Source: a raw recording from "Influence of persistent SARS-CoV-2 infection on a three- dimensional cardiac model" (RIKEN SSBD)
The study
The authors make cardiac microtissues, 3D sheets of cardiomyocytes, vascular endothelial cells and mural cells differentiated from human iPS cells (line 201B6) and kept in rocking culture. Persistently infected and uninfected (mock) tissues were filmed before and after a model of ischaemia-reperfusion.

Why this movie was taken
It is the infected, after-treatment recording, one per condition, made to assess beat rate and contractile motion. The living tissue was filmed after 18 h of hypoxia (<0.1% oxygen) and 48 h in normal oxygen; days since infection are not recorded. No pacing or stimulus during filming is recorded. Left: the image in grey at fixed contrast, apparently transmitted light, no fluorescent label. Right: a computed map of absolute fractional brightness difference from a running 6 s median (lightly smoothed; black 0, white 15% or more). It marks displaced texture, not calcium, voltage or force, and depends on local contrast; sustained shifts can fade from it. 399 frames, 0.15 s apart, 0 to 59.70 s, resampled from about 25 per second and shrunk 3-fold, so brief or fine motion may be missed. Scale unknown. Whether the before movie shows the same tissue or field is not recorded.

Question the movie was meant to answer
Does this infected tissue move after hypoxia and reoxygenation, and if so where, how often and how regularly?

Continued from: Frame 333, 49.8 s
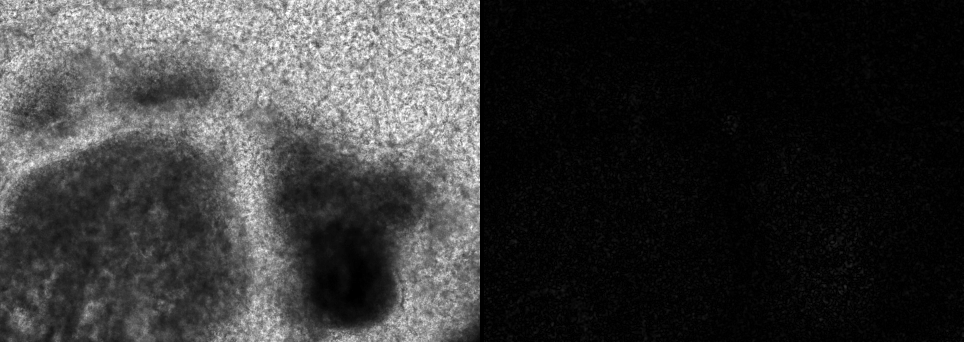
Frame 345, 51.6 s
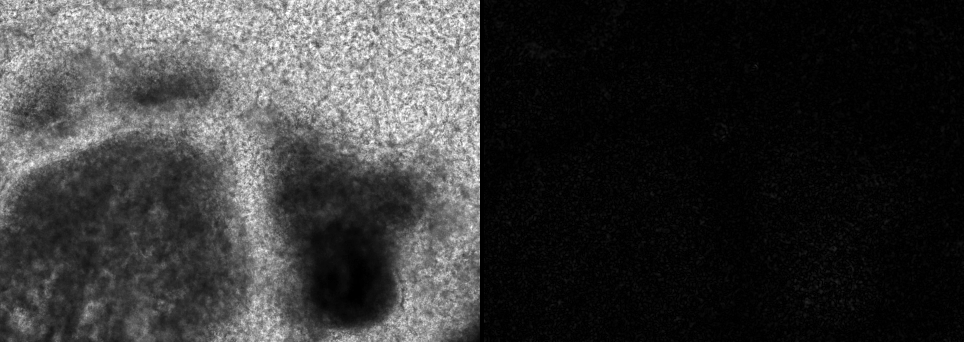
The tissue is still resting at 51.6 s, so the beat I expected near 51.4 s has not visibly arrived. The border patches, lobe, broad mass and knot hold their outlines, and no pulse runs along the outer margin. A contraction as strong and as long as the earlier ones would have shown. About 5.1 s have now passed since the 46.5 s beat, which equals the longest gap so far. A pacemaking site reaching threshold a little later is enough to explain this; it is too soon to call a dropped beat.

Faint signal appears near the outermost patch at 51.6 s, where motion is usually strongest, but beats begin on the knot side, which is still. It more probably belongs to a weak, broad arc that enters above the patches from about 50.4 s and drifts gradually inward, like the earlier defocused particles.

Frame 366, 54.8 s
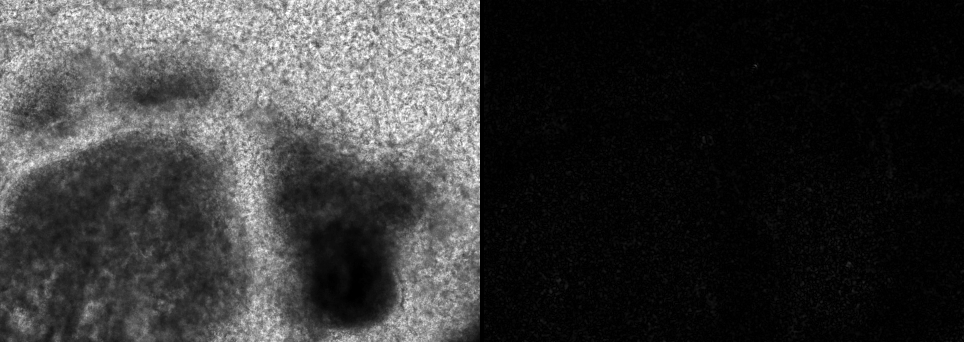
The tissue does beat, but late: the lobe and patches are quiet at 51.6 s, movement borders the lobe and knot at 52.2 s, the whole arc peaks near 52.4 s, and only traces at the outermost patch remain by 52.6 s. About 5.9 s separate this beat from the one at 46.5 s, the longest interval so far, so "regular" needs softening. The contraction itself is as strong and brisk as ever, so the delay probably lies in the pacemaking cells, which reached threshold later this time; one late beat cannot show progressive slowing. The faint signal at 51.6 s came too early to be its first pull.

At 52.2 s motion lies along the lobe's outer edge, in the gap beside the knot and in the region beyond it, while the outermost patch is nearly still; the patch is fully displaced 0.15 s later. This is the sequence of earlier beats caught at their start, so the late impulse probably comes from the usual site on the knot side and not from a new focus. Pulling could produce the same order. The tissue then rests to 54.8 s.

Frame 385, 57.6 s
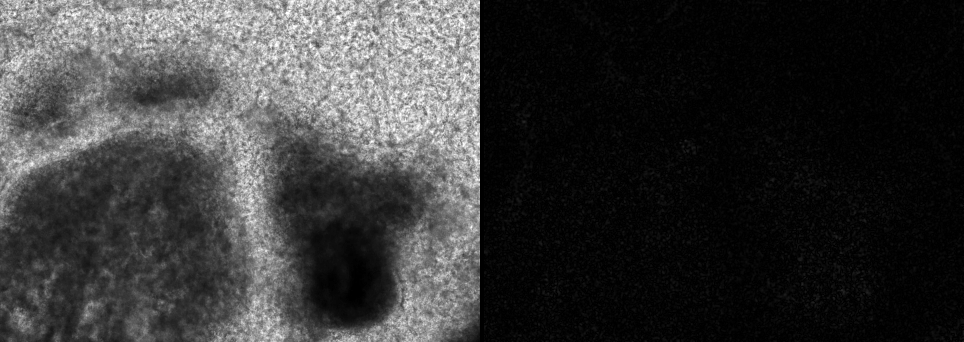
The tissue stays at rest from 54.8 to 57.6 s, with the border patches, lobe, broad mass and knot all holding their outlines and no pulse along the outer margin. At the 4.9 s cycle kept through most of the minute, a beat was due near 57.3 s and has not come, so the pacemaking cells are probably again reaching threshold late. No weak or local twitch interrupts the pause, although one too small for this view could escape.

About 5.2 s have passed since the 52.4 s beat, still short of the 5.9 s interval before it. The pause therefore suggests late firing without showing a dropped beat or arrest.

The faint grain over the knot stays steady without building into a pulse, so it remains noise in dense tissue rather than weak, disorganised contraction.

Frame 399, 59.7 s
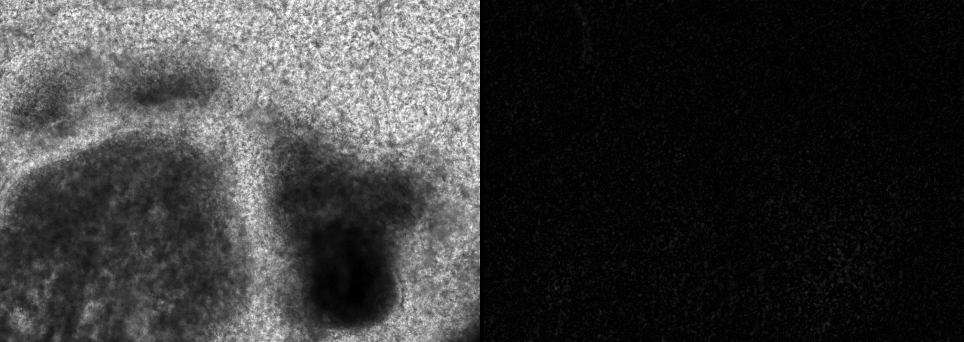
The tissue beats once more, later still: the patches and lobe are quiet at 58.4 s, move together at 58.6 s, leave a trace mainly at the outermost patch by 59.0 s and are at rest by 59.4 s. About 6.3 s separate this beat from the last, after 5.9 s. Following a run of intervals near 4.9 s, two lengthening ones suggest the pacemaking cells are reaching threshold later, perhaps from injury or cooling. Other iPS-derived cardiomyocytes do slow strongly on cooling (PMC10098744). An earlier lengthening levelled off, so this may be wandering rate.

The contraction stays brisk and keeps its usual pattern. Its very start falls between views, but at 58.65 s the knot side has finished its outward excursion while the outermost patch is still short of its peak, which fits the usual order.

Over the minute, this infected tissue moves after hypoxia and reoxygenation: twelve beats, about 12 per minute, none dropped or added. Motion is strongest along the outer border; timing is regular for most of the minute and slower at its end. This movie alone cannot assign the slowness to infection or hypoxia.

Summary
This human iPS-derived cardiac microtissue contracts without recorded pacing. Its cardiomyocytes therefore probably still generate impulses, release calcium and shorten their sarcomeres. It beats twelve times, at about 2.9, 7.3, 11.9, 16.8, 21.8, 26.5, 31.6, 36.6, 41.5, 46.5, 52.4 and 58.7 s, with nearly the same strength and pattern each time.

Each contraction is brief. Strong motion lasts about 0.3 s and the patches and lobe are at rest within about 0.8 s, leaving the tissue still most of the time. At the peak the outer margins draw inward: the outermost patch moves toward the lobe and the lobe's outer edge moves in, while the broad mass shifts roughly a sixth as far as the patch or less. Movement starts beside and beyond the knot and reaches the outermost patch about 0.15 s later. Beat spacing lengthens from 4.4 to 5.0 s over the first five beats, holds near 4.9 s, then stretches to 5.9 and 6.3 s.

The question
Yes, this infected tissue moves after hypoxia and reoxygenation. It beats about 12 times per minute, with no missed or extra beat visible. The rhythm is steady from 12 to 46.5 s (4.9 s, varying by about 0.1 s), then slows. Movement is strongest at the outermost patch, along the lobe's outer edge and into the pale gap. "Where" remains partly uncertain, because the knot is too dense to show motion well and pulled tissue looks like contracting tissue.

The companion recordings limit what the rate can mean. The infected tissue filmed before treatment was already slow, with nine beats in a minute and one 9.6 s gap. Uninfected tissue beat every 2.1 to 2.3 s after treatment, but only five times, irregularly, before it. With one recording per condition and possibly different fields, the slow rate cannot be assigned to infection or hypoxia, and it gives no sign that hypoxia slowed this tissue. Infected iPS-derived cardiomyocytes can beat slowly and erratically in other work (PMC8791272); here the beat is slow but mostly regular.

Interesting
1. The pacemaking cells fire later near the end, with the last two intervals the longest. The lengthening is near certain; its cause is unknown. Cooling is a strong candidate, since iPS-derived cardiomyocytes in one study slowed from 78 to 29 beats per minute between 36 and 24 °C (PMC10098744), but injury or a wandering rate would look the same. Longer filming at controlled temperature, with voltage dye and mock tissue, would test it.

2. Contraction begins on the knot side in all twelve beats. When first caught, tissue beside or beyond the knot is ahead of the outermost patch, and its first shift runs away from the patches and grows toward the edge of view, so the leading site may lie outside the field. The order of movement is near certain; whether it is conduction or pulling is not. Full-rate voltage or calcium mapping would show it, and cutting between the regions would test coupling.

3. A small region in the medium, far from the tissue in view, shifts about 0.6 s after every beat, when the patches and lobe are nearly or fully at rest. A neighbouring piece contracting late, through slow conduction, or fluid pushed by the beat could explain it. Confidence in either is low. A wider field would decide.

4. The broad mass barely moves, although its texture is clear enough to follow. It may have lost myocytes, or be stiff or scarred. Confidence in any one is low. Calcium imaging, then troponin, viral antigen, cell-death and collagen staining of the same tissue, would separate these.

